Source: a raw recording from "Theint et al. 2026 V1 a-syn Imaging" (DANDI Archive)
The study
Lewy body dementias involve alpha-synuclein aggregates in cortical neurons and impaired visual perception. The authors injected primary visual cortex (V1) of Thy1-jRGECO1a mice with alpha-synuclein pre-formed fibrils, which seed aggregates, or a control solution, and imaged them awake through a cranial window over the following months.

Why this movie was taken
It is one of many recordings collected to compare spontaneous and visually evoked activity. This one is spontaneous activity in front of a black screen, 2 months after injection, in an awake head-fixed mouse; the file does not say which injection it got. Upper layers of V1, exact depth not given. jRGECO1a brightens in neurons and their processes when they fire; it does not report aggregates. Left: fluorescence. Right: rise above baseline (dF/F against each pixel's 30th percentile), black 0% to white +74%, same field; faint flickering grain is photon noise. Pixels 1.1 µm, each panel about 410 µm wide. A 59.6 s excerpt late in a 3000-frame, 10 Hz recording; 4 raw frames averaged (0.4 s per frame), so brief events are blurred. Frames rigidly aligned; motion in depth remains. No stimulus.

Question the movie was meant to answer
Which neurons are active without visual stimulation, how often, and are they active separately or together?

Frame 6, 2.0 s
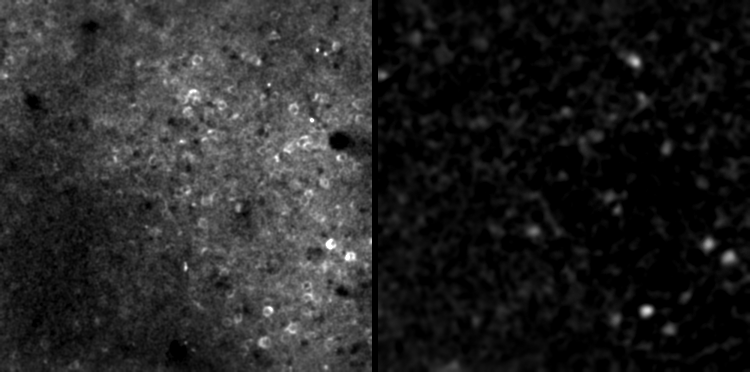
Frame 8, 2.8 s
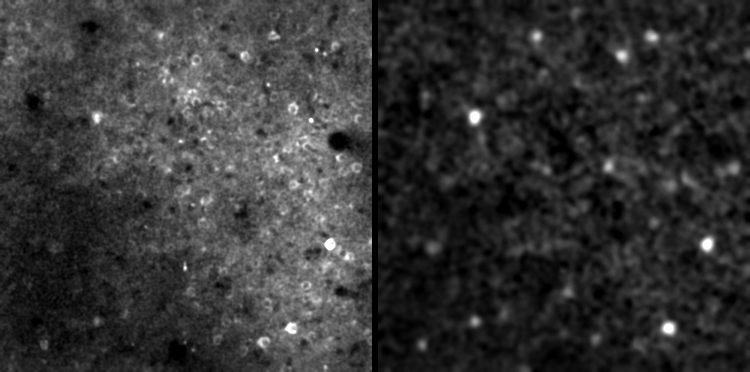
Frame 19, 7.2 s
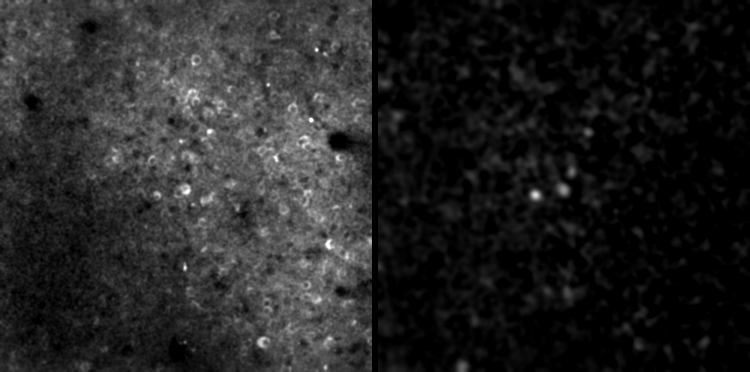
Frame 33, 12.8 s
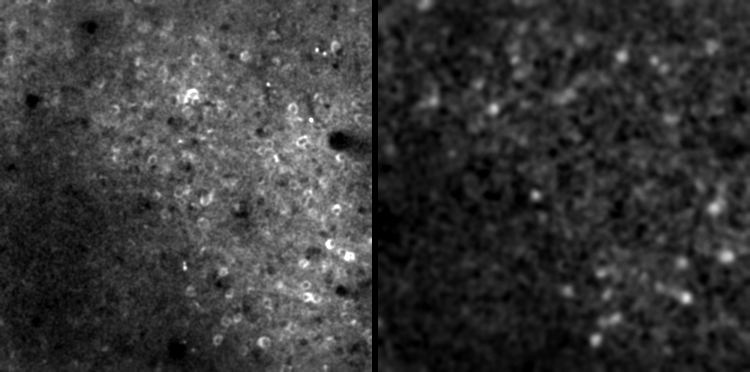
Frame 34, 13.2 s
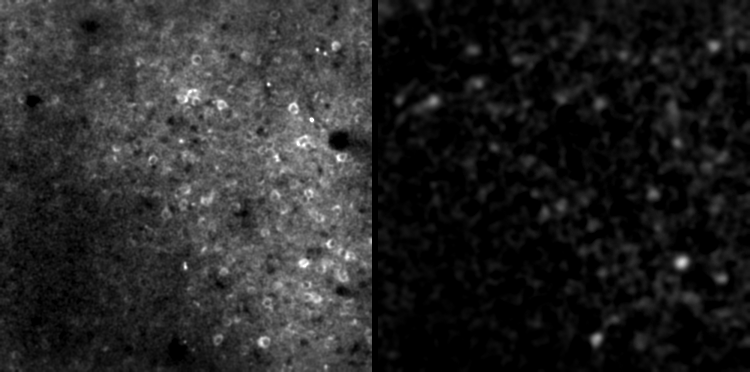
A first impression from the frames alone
Adjacent neurons fire in a repeated order: one bursts, its neighbour follows within about 0.4-2.4 s. Seen, combining frames and notes: the left member is bright at 10.8, 17.6, 33.6, 37.2 and 49.6 s. The right member is next clearly bright at 12.8, 20.0, 34.0, 38.4-38.8 and 50.4-50.8 s. At 2.0-3.2 s they overlap: both are raised at 2.0 s, mainly the left at 2.8 s, and both again at 3.2 s. The notes treated individual cases as handovers or separate firing, not as a repeated order. The follower appears both when neuropil is high (12.8, 20.0 s) and low (38.8, 50.8 s), so one global state does not explain it. The lags are far too long for a single synapse. Inference: they may sit at different steps of a slow cortical sequence, or alternate through shared inhibition. Possible counterexamples are the left cell's moderate signals at 44.0 and 56.0 s, with no clear follower in the frames shown.

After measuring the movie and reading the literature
Neighbouring neurons' repeated firing order: chance not excluded
In one minute of recording from mouse visual cortex, one neuron's six strongest flashes were each followed within 2.4 seconds by a flash of its neighbour, but only about two-thirds of all its flashes were, and whether this beats chance among about a thousand pair orders depends on how the cells are outlined.

The deciding test, a correlogram over the full 300 s recording and other sessions of this field, could not be run: only a 60 s excerpt is available, and 0 of 5 other movies show the field. The source paper could not be read.

What is seen. Two ring-shaped neuronal somata lie about 26 µm apart. The left cell's six largest peaks are each followed 0.4-2.4 s later by a right-cell peak; random shifts give 2.25. Four are clean handovers. At 2.8 s the right cell was already raised, and at 58.4 s both rise together. Automatic outlines give 5 of 6. With all 16 left peaks, 11 are followed against 8.7 expected (p=0.16). Five left peaks lack a follower and five right peaks lack a leader. The lagged correlation, 0.24 at 1.2 s, comes mainly from the first half; the second half is nearly flat.

Could processing make it? Display clipping is heavy in the fluorescence panel, but the dF/F panel shows the same order. Averaging to 0.4 s cannot create lags of 0.8-2 s, though it leaves a one-frame lag uncertain. Excerpting matters most: few events leave much room for coincidence. Neuropil or population brightening does not explain it. Depth motion is not fully excluded: regressing its proxies keeps the lag peak at 0.24 but lowers the score to 5 of 6.

Is it more than chance? As a class, no: this clip has 4 ordered neighbour pairs of 962 at 6/6 against 2.23 in shuffles, and all six movies have 14 against 12.75. For this pair the evidence is divided. On combined strong-event score it ranks first of 962. With hand-drawn outlines 1.5% of shuffled clips contain a pair as good; with the automatic outlines used for every other pair, 21% do. The combined score uses thresholds known to favour the pair, and hand outlines were drawn only for it, so I weigh 0.21 more. Jitter tests of strong events are nominally significant, those of all events are not at ±2.4 or ±4.8 s.

I therefore judge coincidence through selection likeliest (about 75%) and a real slow order in this pair possible (about 18%). Its cause is untested. Neither a slow sequence nor shared inhibition was measured; zero-lag correlation is slightly positive, which speaks against simple alternation. Nearest opened work, PMC8376248, already reports surrogate-tested coactive pairs and temporal sequences in awake mouse V1; only this pair's order would be new.

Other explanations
1. A true slow order in this pair (successive steps of a slow sequence, or other drive reaching the cells at different delays). For: 6 of 6 strong events, family-wise p=0.015 with hand ROIs, lag peak kept after removing population median (0.27) and after regressing motion and brightness proxies (0.24). Against: family-wise p=0.21 with automatic ROIs, variable lag, second half near flat, weaker events not followed above chance. About 18%. Cause untested.
2. Alternation through shared inhibition. For: the left cell is at its low baseline when the right peaks at 20.0, 38.4 and 50.4 s. Against: both are high at 3.2 and 58.4-58.8 s, zero-lag r +0.08, not negative. About 3%; inhibition was not measured.
3. Motion in depth. For: it is uncorrected; sharpness falls weakly with both cells (rho -0.25, -0.24), template correlation with the right cell (-0.22), vessel contrast with the left (+0.27); proxies incl. five image components explain 44% (left) and 22% (right) of variance, though these may hold real population activity, and regressing them lowers the score from 6 to 5 of 6, and from 5 to 4 with equal counts (reverse 1 to 2). Against: the lag peak stays at 0.24; sharpness does not move oppositely for the two cells; local xy shift under 0.5 px. About 3%; no z-stack exists to settle it.
4. Shared neuropil brightening: rings correlate 0.94, but the lag survives subtraction and population removal. About 1%.
5. Clipping: present, but the order is the same in the dF/F panel.

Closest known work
Nearest: PMC8376248 (opened, passages). Spontaneous and evoked activity in L2/3 of awake mouse V1; coactive pairs defined against 1000 circular-shift surrogates, and temporal sequences persisting across days found with seqNMF. Same: tissue, awake two-photon imaging, surrogate logic. Differs: multi-neuron ensembles and sequences in repeated sessions. Left as new, if real: only the 0.4-2 s order of one adjacent pair.
PMC3689151 (opened, passages): repeated spike sequences above surrogate level in hippocampal CA3 ex vivo, delays under 500 ms; the excess falls as timing is loosened. Differs: preparation and millisecond scale.
PMC8643497 (opened, passages): striatal fibril seeding, awake somatosensory cortex; pairwise correlation unchanged when stationary, raised during whisking. Differs: zero-lag correlation, another area.
PMC11398661 (opened, passages): tests for dependence between autocorrelated series; method background only.
PMC4338011 (not opened; abstract): pairwise correlations of spontaneous V1 activity, awake and under isoflurane.

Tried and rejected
Same-field search in five movies with rotations and mirror images: no match; the control split of this movie matched. Sideways motion, clipping, neuropil and population brightening: none makes the order. Motion and brightness regression: lag peak kept, event score one lower. Single-pair circular-shift p of 0 of 135 at some thresholds: not used as proof, because pair, thresholds and window were chosen after seeing the clip. Smallest-p family test: its floor is 1/136, so it is insensitive. Sensitivity check: an injected follower with 0.4-2.4 s lags scored 5.5 of 6 against 2.1 by chance. Could not be run: full-recording correlogram, other sessions of this field, z-stack control.

